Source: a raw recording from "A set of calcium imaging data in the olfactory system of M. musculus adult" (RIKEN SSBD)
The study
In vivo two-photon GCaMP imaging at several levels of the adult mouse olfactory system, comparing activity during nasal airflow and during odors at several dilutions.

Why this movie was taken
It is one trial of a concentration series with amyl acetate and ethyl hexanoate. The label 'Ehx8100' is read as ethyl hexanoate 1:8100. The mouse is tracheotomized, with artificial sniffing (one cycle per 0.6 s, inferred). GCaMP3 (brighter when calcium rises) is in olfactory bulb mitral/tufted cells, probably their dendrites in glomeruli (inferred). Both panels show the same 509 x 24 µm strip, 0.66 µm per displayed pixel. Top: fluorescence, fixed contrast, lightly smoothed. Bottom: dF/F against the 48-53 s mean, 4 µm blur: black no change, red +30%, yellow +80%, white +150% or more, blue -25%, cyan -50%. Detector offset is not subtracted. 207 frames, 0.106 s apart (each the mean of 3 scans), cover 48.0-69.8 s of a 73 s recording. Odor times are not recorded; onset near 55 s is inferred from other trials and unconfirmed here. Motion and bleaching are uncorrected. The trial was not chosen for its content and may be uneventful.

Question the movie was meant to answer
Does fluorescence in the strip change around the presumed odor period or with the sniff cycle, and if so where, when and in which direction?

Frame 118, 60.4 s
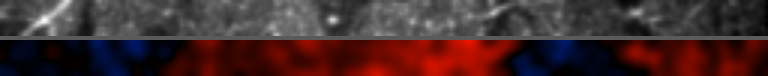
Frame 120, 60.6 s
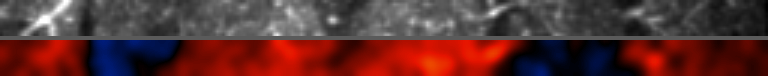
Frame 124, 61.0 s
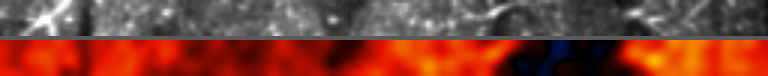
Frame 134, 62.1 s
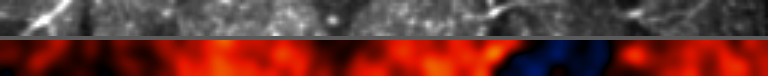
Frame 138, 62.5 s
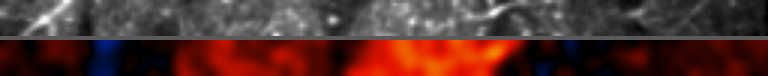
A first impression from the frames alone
Dendrites suppressed or weakly driven during odor give their largest response of the trial near the presumed odor end. Seen: the 60-117 µm patch goes from about -3% at 60.8 s to +30% at 61.0 s and about 50% at 61.2 s. It stays above 20% until 61.9 s, longer than one 0.6 s sniff. The thick process rises with it, and the side branch brightens while the isolated bead stays steady. Known: juxtaglomerular circuits include offset-signalling cells, and inhibition can be followed by rebound. Inference: loss of odor-driven inhibition, rebound firing, sensory off-firing or a flow step at valve closing releases these dendrites. The earlier notes report a similar release time in amyl acetate trials of this strip, which favours a stimulus-locked event but does not exclude the valve.

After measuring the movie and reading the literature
Dendrites quieted by odor surge at odor end
In one mouse's olfactory bulb, two dendrite regions that an odor quiets, at least at first, brighten sharply about six seconds after the odor response starts, probably as the odor ends, in five of five trials examined; the cause was not tested.

What decides the cause could not be tested: there is no blank valve switch, flow record, varied odor duration or axon-terminal movie. What follows separates what is seen from what is guessed.

Mitral and tufted cells send dendrites into glomeruli, where sensory input and inhibition meet. In this ethyl hexanoate trial the patch at 60-117 µm dips when the odor seems to arrive, stays near rest, then climbs from -3% to +49% between 60.8 and 61.2 s and fades over about a second. The thick process at 0-50 µm rises with it, as do other regions, while one glomerulus at 345-400 µm and the isolated bead show no step above noise. The first reader saw a real event, but the process was suppressed only briefly and was mildly raised late in the odor.

Patch and process surge in five of five trials: this one and four with amyl acetate over an 81-fold dilution range. Every surge exceeds all null and mid-odor windows of its own trial. It is the largest value of the excerpt in four of five trials for the patch and three of five for the process. The region beyond 410 µm surges in one of five, this one.

In the four amyl acetate trials the surge follows the odor-on rise by 6.01-6.05 s, and a strongly driven region begins to fall at the same moment. That is why I place odor end near 61 s; it remains an inference. Surge time also follows sniff phase, but so does odor-on time, so a small shift in recording start explains this and I draw no mechanism from it.

A neural offset response is the best reading, about 0.62. Release from inhibition is one form and recovery of sensory input another. A rebound graded by suppression is not supported: less suppressed trials had larger peaks, and the relation fades within amyl acetate. Valve-driven flow and washing-out odor remain at 0.17 each. The patches do respond to sniffing, and the surge map partly resembles that response; but both dip, not surge, at onset in five of five trials. Some regions stay active for about two seconds afterwards, which keeps washout open.

Three-scan averaging and the excerpt limit timing and the meaning of 'trial maximum', but could not create a step confined to some regions. Some scattered neuropil light is included.

Offset activation of mitral/tufted glomerular dendrites, including rebound after suppression, is in print (PMC13066794). What is left is a case in one mouse under imposed sniffing, whose steady rhythm argues against the sniff-burst confound (PMC3610170). The source paper was not found and may plot it.

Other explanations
1. Valve or flow step at closing that excites airflow-sensitive input, 0.17. For: no flow or valve record; both regions respond to sniffs at rest; the surge map correlates with baseline sniff amplitude (0.23-0.58 over the strip, 0.42-0.60 within 0-210 µm). Against: regions dip at onset in 5 of 5; 345-400 µm is flat in Ehx; >410 µm surges in 1 of 5; sniff period stays near 0.60 s. An opening and a closing transient need not be alike, so this is not excluded.
2. Washout: falling odor excites what higher odor suppresses, 0.17. For: in Ehx 240-340 µm stays active about 2 s after 61 s; a small last bump there in amyl acetate; Ehx, the weakest stimulus for 240-340 µm, has the largest surge. Against: patch suppressed at all four amyl acetate dilutions; no patch excitation during the rise.
3. Sensory-neuron recovery or off-firing: inside the main reading (0.22); dendrite imaging cannot separate it.
4. Motion, focus, display or decoding, <0.03. Axial motion is not measured directly, but flat neighbours and a 5 of 5 repeat argue against it.
5. Chance burst, <0.01 for patch and process; for >410 µm (1 of 1 Ehx, 0 of 4 Aa) trial-to-trial variation cannot be excluded.

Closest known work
PMC13066794 (passages opened), nearest: two-photon GCaMP6f of mitral/tufted glomerular dendrites, 5 s odors; onset and offset ensembles are anticorrelated; rebound excitation after suppression is discussed and release of inhibition suggested. Same compartment and phenomenon. Differs: awake, free sniffing, PID-verified timing, many glomeruli. Left as new: only that it occurs under imposed constant sniffing, in one mouse, two regions, five trials.
PMC3578271 (opened): OFF responses in juxtaglomerular neurons, established by varying odor duration, which cannot be done here.
PMC4219419 (opened): off-responses occasional in mitral cells; none detected in almost 1000 external-tufted cell-odor pairs.
PMC3610170 (opened): sniff bursts can give apparent offset responses; here the rhythm stays at 0.6 s.
PMC11908152 (opened): non-monotonic concentration responses of mitral/tufted glomeruli, which supports the washout rival.
PMC7335155 (abstract opening only): antagonistic odor interactions in sensory neurons. PMC4801895 (opened): no match for rebound or offset.

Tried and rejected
Could processing have made it? Each frame averages 3 scans (0.106 s), which blurs the rise and limits half-rise values to interpolation. The 48.0-69.8 s excerpt omits the first 48 s and last 3 s, so 'trial maximum' means maximum of the excerpt. A fixed baseline cannot create a local step. Top and decoded bottom panels agree (r 0.997-1.0), though both come from the same raw data; 100% of patch pixels rise, in both halves of the strip. Top-panel dF/F is inflated by an unknown black level, so bottom values are quoted; their amplitude is understated by unsubtracted offset.
Motion: lateral shift sub-pixel in the main movie; whole-strip registration failures in Aa100 and Aa900 (sd 144, 84 px) are failed matches, and local windows average below 1 px.
Sniff locking: surge time follows resting sniff phase (r 0.983 patch, 0.997 process, n = 5, permutation p 0.025, 0.017; residual sd 21 and 5 ms), but the odor-on time shifts with it too, so a rigid shift of recording start explains it. It does not show gating by inhalation.
Spatial anticorrelation between surge and onset change (-0.75 to -0.86 over the strip) is inflated in amyl acetate by driven regions decaying; within 0-210 µm it is -0.50 to -0.82.
Graded rebound: no support. The dark stripe near 57 µm also brightens (0.110 to 0.156), so scattered neuropil light contributes. 120-200 µm clears its null in 3 of 5 trials only, and 345-400 µm rises in Aa100 (+0.193).

